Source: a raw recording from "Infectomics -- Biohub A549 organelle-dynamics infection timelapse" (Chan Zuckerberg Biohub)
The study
Live A549 human lung adenocarcinoma cells carrying fluorescent reporters were filmed on Mantis, a correlative label-free and light-sheet microscope, under three conditions: uninfected, dengue virus (MOI 5) and Zika virus (MOI 5), with 81 fields in one well each. The collection was made to record cell and organelle dynamics during infection.

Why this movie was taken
It is one of the Zika virus fields, not chosen for what it shows, and may be uneventful. Left panel: fluorescence, green = CAAX-mScarlet (plasma membrane), magenta = H2B-IFP (nucleus). Right panel: label-free phase of the same field, one plane. No channel reports which cells are infected. 11 frames, 120 min apart, from 5 to 25 h after infection (taking the archive's 'hours post perturbation' as the first frame); 0.260 µm per pixel. Fluorescence is a projection that may not span the cells' whole depth, shown with gamma 0.7 and fixed contrast; the brightest parts can saturate. Bleaching, drift and focus are uncorrected. Cells can change or move a lot between frames. Fields of one well may overlap, so they are not independent replicates.

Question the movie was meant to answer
Do the shape, membrane, nuclei, number or position of cells change over this period after Zika virus was added, and if so, how and when?

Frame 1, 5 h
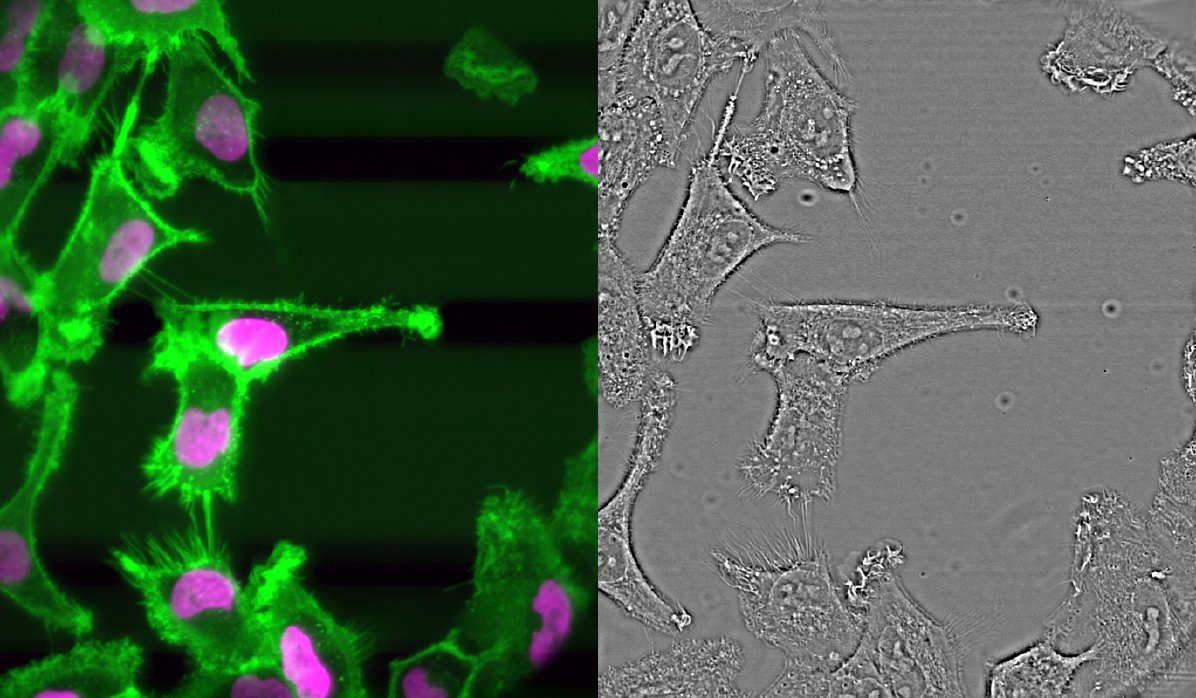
These are A549 lung epithelial cells at low density, with open substrate to crawl into. CAAX-mScarlet, anchored by a lipid tail to the inner face of the plasma membrane, outlines their edges, and H2B-IFP marks chromatin. Such cells normally spread by actin-driven protrusion, grip through adhesions, retract their rears and divide about once a day. Zika virus is known to enter by endocytosis, release its RNA from acidifying endosomes and replicate on remodelled ER. The film asks whether that hidden programme eventually alters cell shape, adhesion, nuclei or number. At 5 h, known timing would put infected cells around early translation and replication, before most progeny release, but nothing here identifies which cells are infected.

For now the cells look healthy and motile. They are flat and attached, with ruffled edges and fringes of filopodia or retraction fibres; the central cell extends one long process with a membrane-rich tip, and thin strands link it to its neighbour. Membrane-marker puncta around its nucleus are probably endosomes. The nuclei appear to be in interphase, with nucleoli visible in phase; the notched nucleus below is intact, and such lobing is common in A549 cells. H2B brightness differs between cells, probably through reporter expression. No cell is clearly rounded, mitotic or fragmenting, giving a baseline without obvious cytopathic effect.

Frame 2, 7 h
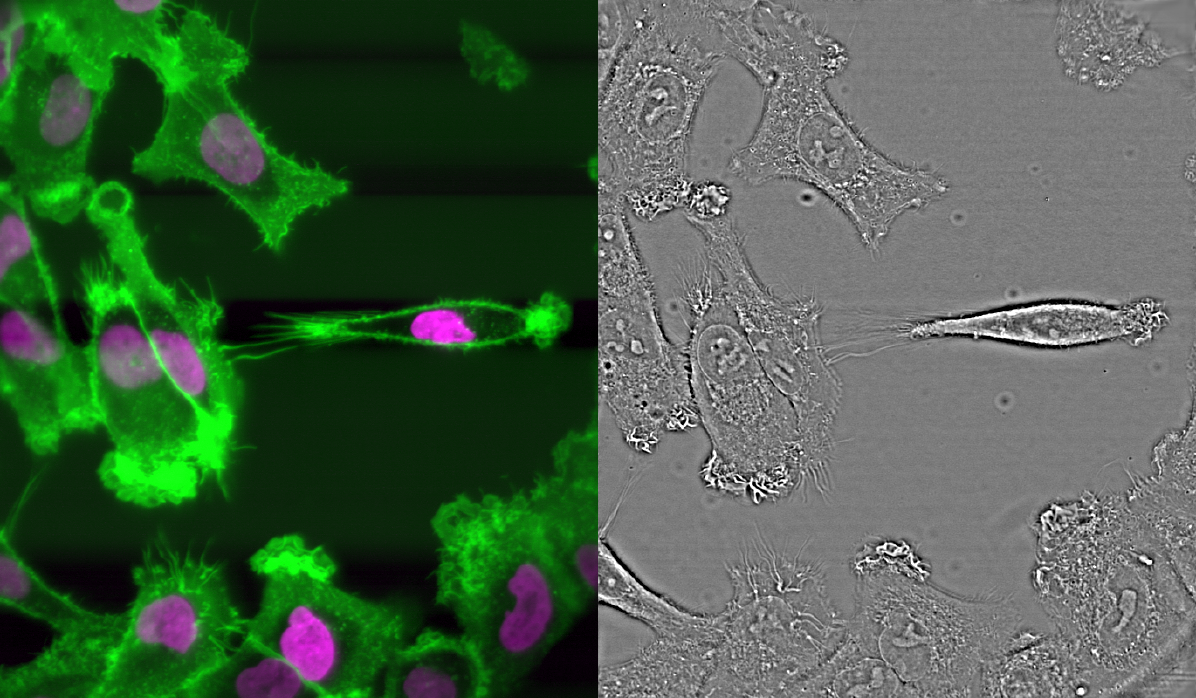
The central cell has crawled into open space rather than being immobilised by infection. The membrane-rich tip seen at 5 h was evidently its leading edge. The tip has moved on and the strongly H2B-labelled nucleus has followed about 50 µm in two hours, while the rear has pulled in, leaving a fan of retraction fibres. The body is now a narrow spindle with a bright phase edge, suggesting it is thicker and less spread. Actin assembly at the front and myosin contraction behind, with delayed release of rear adhesions, probably drive this.

The neighbours behind it have rearranged too. Two nuclei now lie side by side with a membrane line crossing between them, so these are probably two crowded or overlapping cells rather than a fused or binucleate one, though two-hour gaps leave their identities uncertain. Ruffles persist at several margins, and one process ends in a membrane ring, possibly a curled or circular ruffle. No mitosis, death or clear cytopathic effect is visible.

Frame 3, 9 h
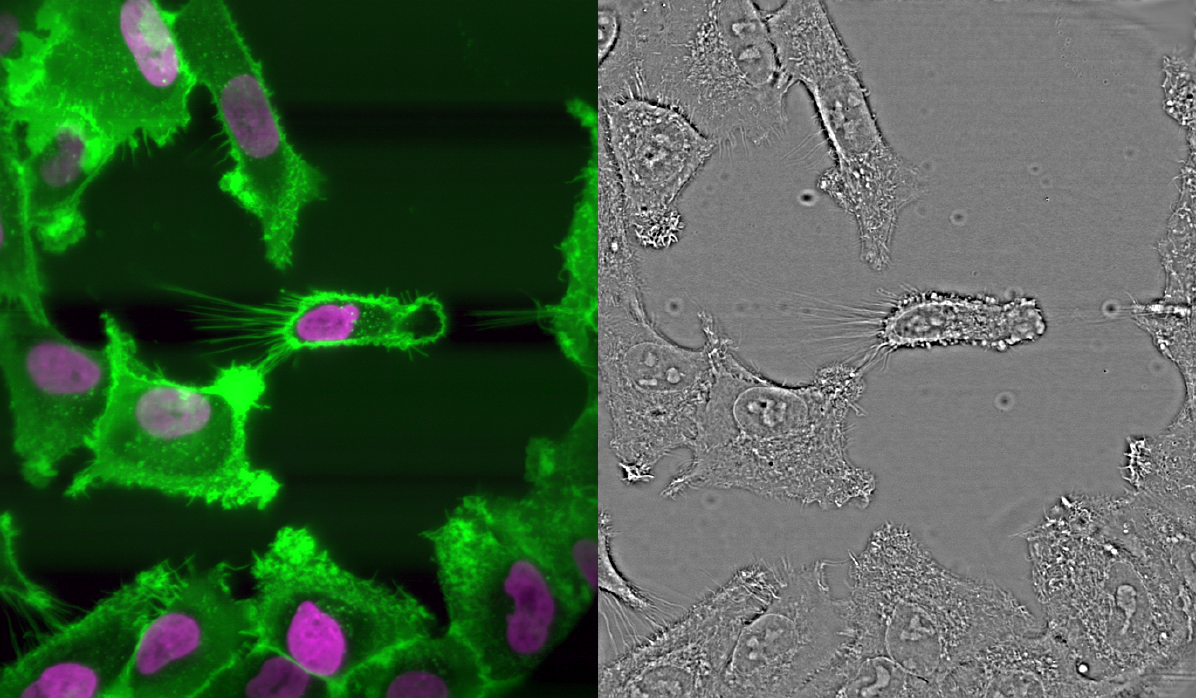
One crowded neighbour has probably separated from its partner and crawled into the gap. Of the two nuclei lying side by side at 7 h, only the dimmer one remains in the flat cell, while a nucleus with stronger H2B signal now sits in a narrow cell about 40 µm from where it lay beside its partner. This supports two overlapping cells rather than fusion. The new cell's rear trails a fan of retraction fibres, and strands still link it to the membrane-rich knot on its former neighbour. The earlier spindle cell probably continued across the gap: similar fibres now extend back from the cells on the far side. Reversal by that same cell is less likely but cannot be excluded with two-hour gaps.

The emerging cell is thick and knobbly, with a membrane-lined ring at its front, possibly a curled ruffle or large macropinocytic cup. Its nucleus has a small lobe, perhaps squeezed during migration. Adhesion and motility persist; no mitosis, death or clear cytopathic effect is visible.

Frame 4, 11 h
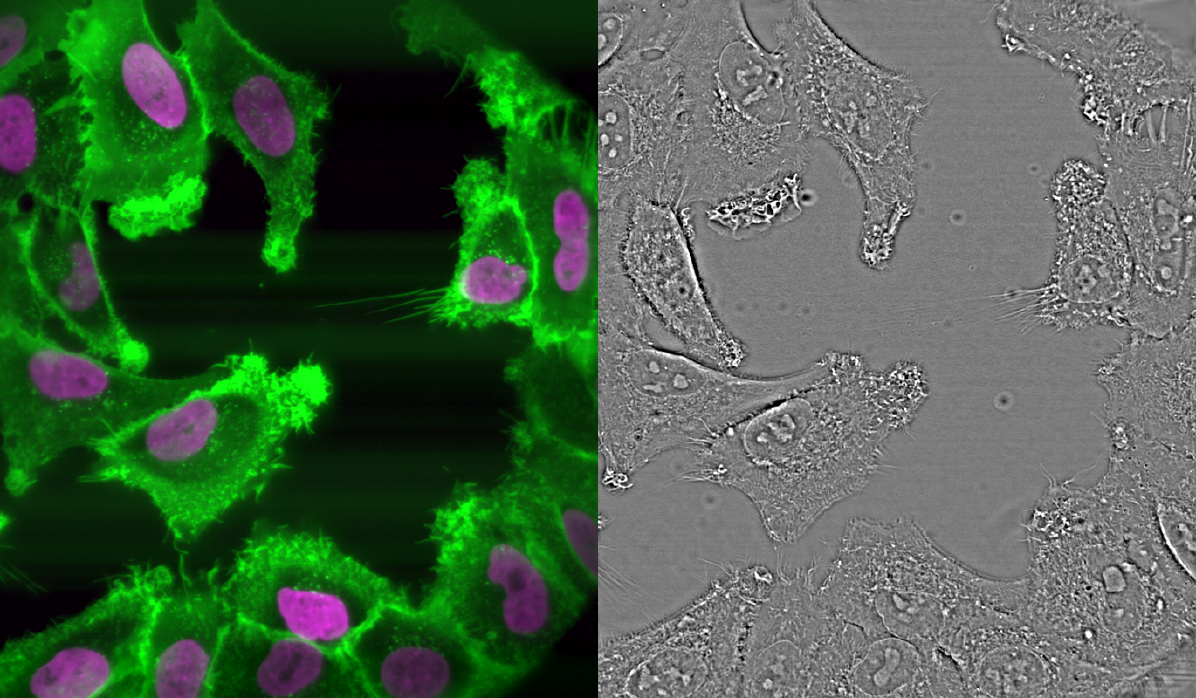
The emigrating cell has probably crossed the gap and stopped against the cells on the far side. Its small nuclear lobe, membrane-marker puncta and trailing retraction fibres identify it about 45 µm from its 9 h position. It has spread from a narrow spindle into a broader shape, with a strong membrane line along its new neighbour and a ruffled lobe pointing along that border. This suggests contact has redirected its protrusion, perhaps through local Rac suppression as in contact inhibition of locomotion. The nuclear lobe outlasts the narrow, elongated phase, so a brief squeeze while crossing does not fully explain it.

Its former neighbour has lost the linking strands and polarised toward the gap, the membrane-rich knot apparently becoming part of a ruffling front. The upper-left cell has also built a large, densely folded ruffle. One far-side nucleus is dumbbell-shaped, but its cell stays flat, arguing against mitosis. No cell death or clear cytopathic effect is visible; adhesion and motility continue at 11 h.

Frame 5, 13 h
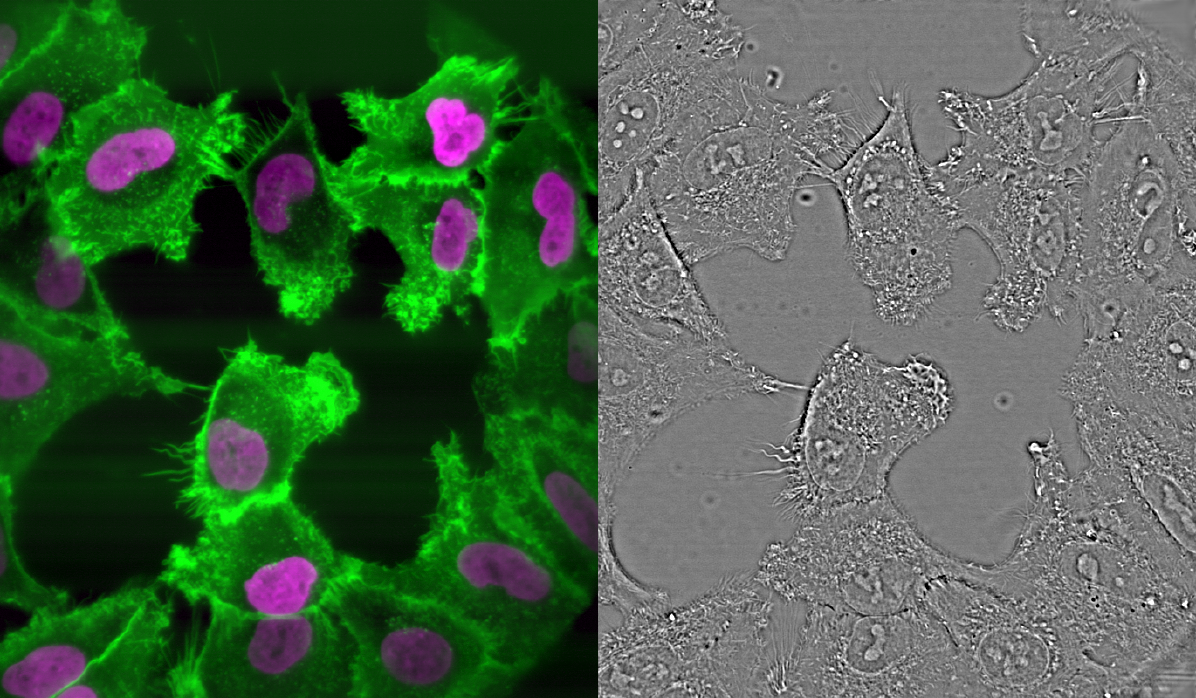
The cells around the gap have shifted their fronts into it, narrowing it from several sides. The upper cell's thin process has widened into a ruffling lamella, and the cell has pulled away from its left partner, leaving a comb of membrane strands. That partner's folded ruffle has given way to flatter, spread lamella. The emigrating cell, still carrying its nuclear lobe, has moved up and lost its trailing fibres; its main ruffle now faces the gap, consistent with contact redirecting protrusion. A brightly H2B-labelled cell has joined it, probably from outside the field.

The upper cell's nucleus has changed from oval to kidney-shaped, indented toward its front. In other cells Zika's perinuclear ER factories and cytoskeletal cage can indent nuclei, but migration forces or the centrosome-Golgi region could do the same, and notched nuclei were present at 5 h. The newcomer's multilobed nucleus retains nucleoli and lies in a spread cell, arguing against apoptosis. The far-side dumbbell nucleus persists, further arguing against mitosis.

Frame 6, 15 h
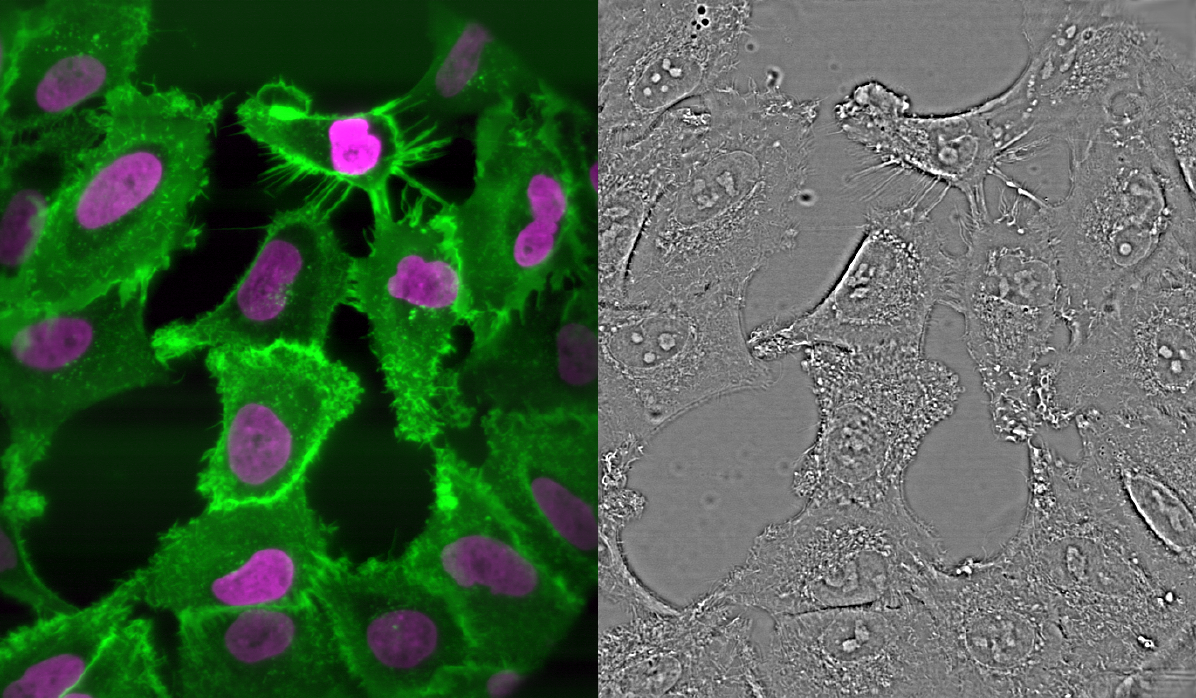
The cells have bridged the gap from above and below, splitting it into two smaller openings. The upper cell has crawled down to meet the central cell, whose knob-like ruffle has spread into a broad front along the contact. The upper cell's ruffling front no longer points straight down but sideways into open space, further support for contact redirecting protrusion. The lobed-nucleus cell has stretched a long lamella down toward the far-side cells.

The upper cell's deep nuclear notch has largely relaxed, with membrane-marker puncta clustered beside what remains. That reversibility favours migration forces or a centrosome-recycling endosome region over a fixed viral cage, though it does not exclude infection.

The brightly labelled newcomer has pulled away from its neighbours and narrowed, leaving long retraction fibres and a curled ruffle at its front. Its nucleus is more compact and brighter, probably thicker as the cell contracted. A visible nucleolus and the polarised shape argue against mitosis or apoptosis. No clear cytopathic effect is visible.

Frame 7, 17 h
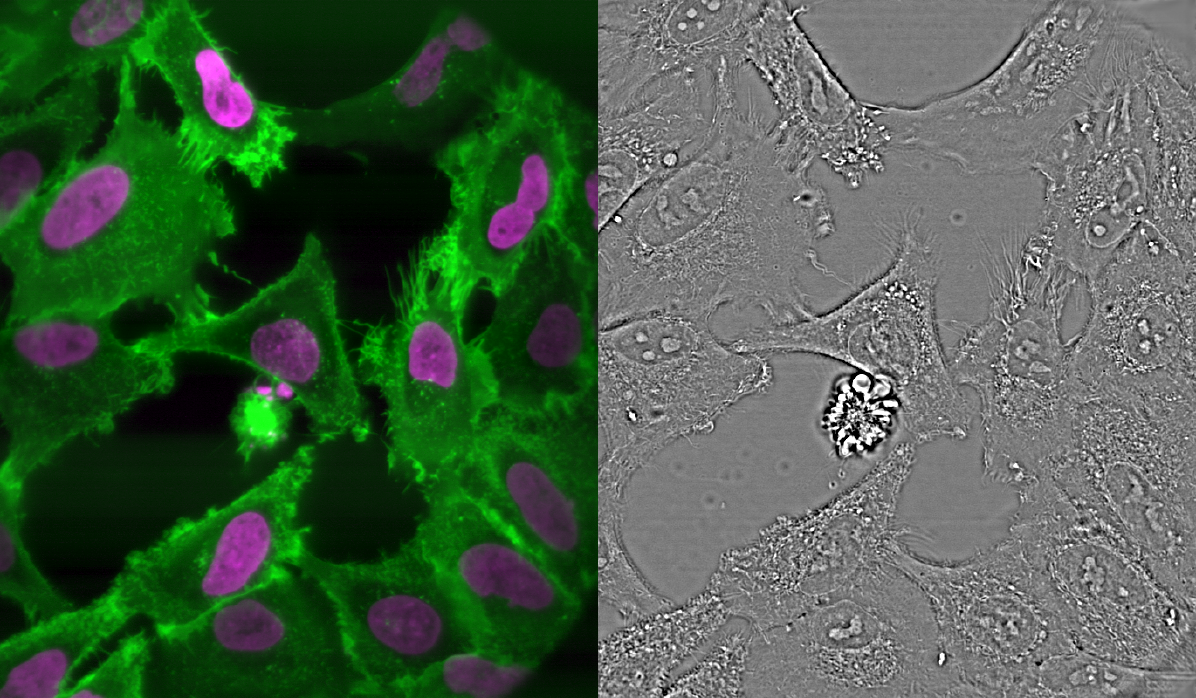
The central cell that had linked the two sides of the gap has probably died by apoptosis, the first clear death in this field. At 15 h it was spread and ruffling with an intact interphase nucleus. Now its place holds a shrunken, knobbly, strongly refractile body rich in membrane marker, with small, bright H2B fragments at its edge. Caspases probably drove chromatin breakdown and ROCK-powered blebbing within two hours. A failed mitosis or a drifting corpse is less likely: the surviving upper nucleus keeps its own H2B content, and no other nucleus accounts for the missing cell. In other work Zika lowers A549 viability by 24 h (PMC10470596), but 17 h is fairly early and one death could be spontaneous or light-induced.

The gap reopens, and the cell below now points a process toward the corpse; the upper cell has shifted down about 20 µm to lie beside it. The lobed-nucleus cell has advanced downward, trailing retraction fibres, and its nucleus has smoothed, so that lobing was at least partly reversible. The bright newcomer has probably reversed toward the upper left, still attached.

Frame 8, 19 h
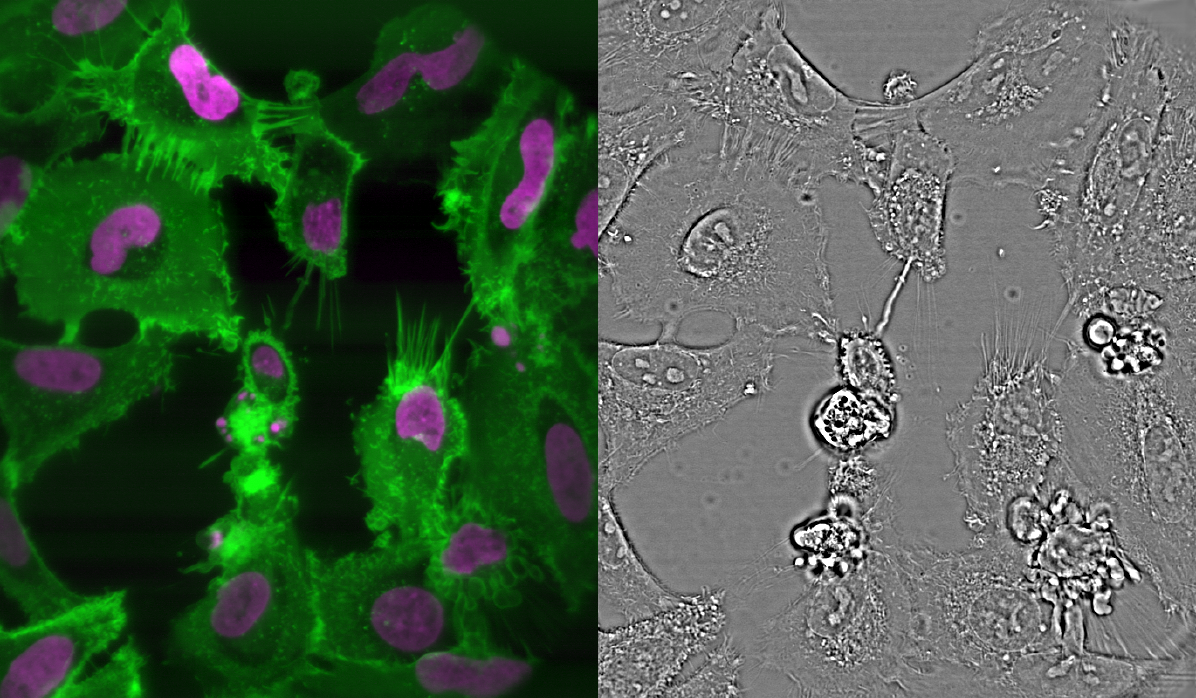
Death and division have both happened here within two hours. The original corpse persists, ringed by H2B fragments. New refractile bodies with small H2B fragments lie below it and to the right, where a dim interphase nucleus has disappeared. The lower body is probably the strongly labelled cell that had pointed at the corpse: only the dimmer of the two nuclei there remains. At lower right, a cell is covered in large blebs but keeps a contracted, angular, unfragmented nucleus, probably an early execution stage in which ROCK-driven contraction precedes chromatin breakdown. Apoptosis late in Zika's first replication cycle would fit, but light damage or spontaneous death cannot be excluded without an infection label.

The upper cell, in contrast, has very probably divided. Where one nucleus of about 230 µm² stood at 17 h, two small poorly spread cells now carry smaller nuclei of about 120 and 50 µm², joined across the gap by a thick membrane tether more than 20 µm long, as expected of a late intercellular bridge between separating daughters. A fine H2B thread runs from the upper nucleus toward that tether, suggesting lagging or bridging chromatin. Mitosis itself fell between frames, and the lower daughter's unspread shape leaves its H2B content hard to judge. The upper-left cell's oval nucleus is kidney-shaped again, while that cell stays well spread, so indentation does not by itself signal death.

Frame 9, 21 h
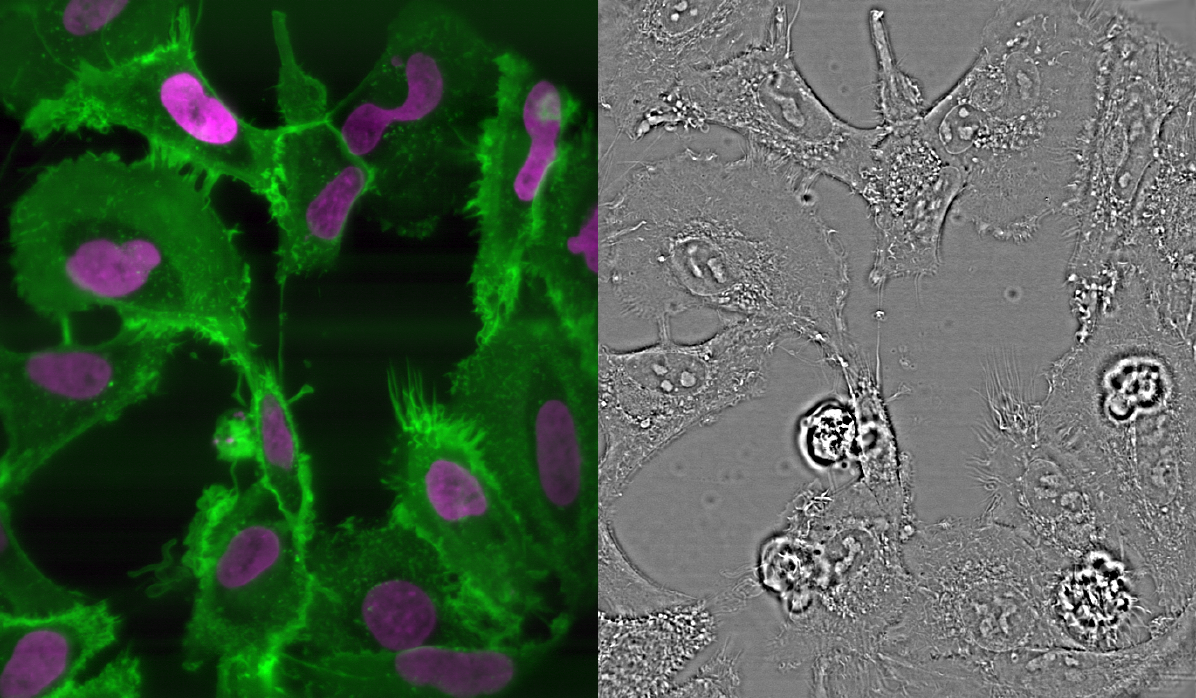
No further cell has visibly begun dying: the four refractile bodies at 21 h match the three corpses and blebbing cell at 19 h. That makes 17-19 h look like a burst rather than accelerating loss. The blebbing cell has apparently finished dying, collapsing into a granular body without its contracted nucleus. Missing H2B could mean chromatin breakdown or leakage, or a corpse lifted beyond the projection. The neighbour whose nucleus was lobed at 15 h has crawled about 20 µm toward this corpse, trailing retraction fibres.

The two probable daughters are spreading and re-entering interphase shape. The lower one now lies flattened and elongated beside the first corpse, its nucleus doubled in area, and touches cells above and below, re-forming a narrow bridge across the gap. Survival beside a corpse argues against death simply spreading by contact. The upper one has pulled back toward its neighbours, its nucleus larger too, and the thick tether has thinned to a strand, as when daughters crawl apart before final separation.

At upper right a dim, two-lobed nucleus has bent into a horseshoe, with a small H2B body close by, possibly a micronucleus. It belongs to a flat cell that entered from the field's edge, not to the far-side cell with the dumbbell nucleus, whose own constricted nucleus still lies beside it.

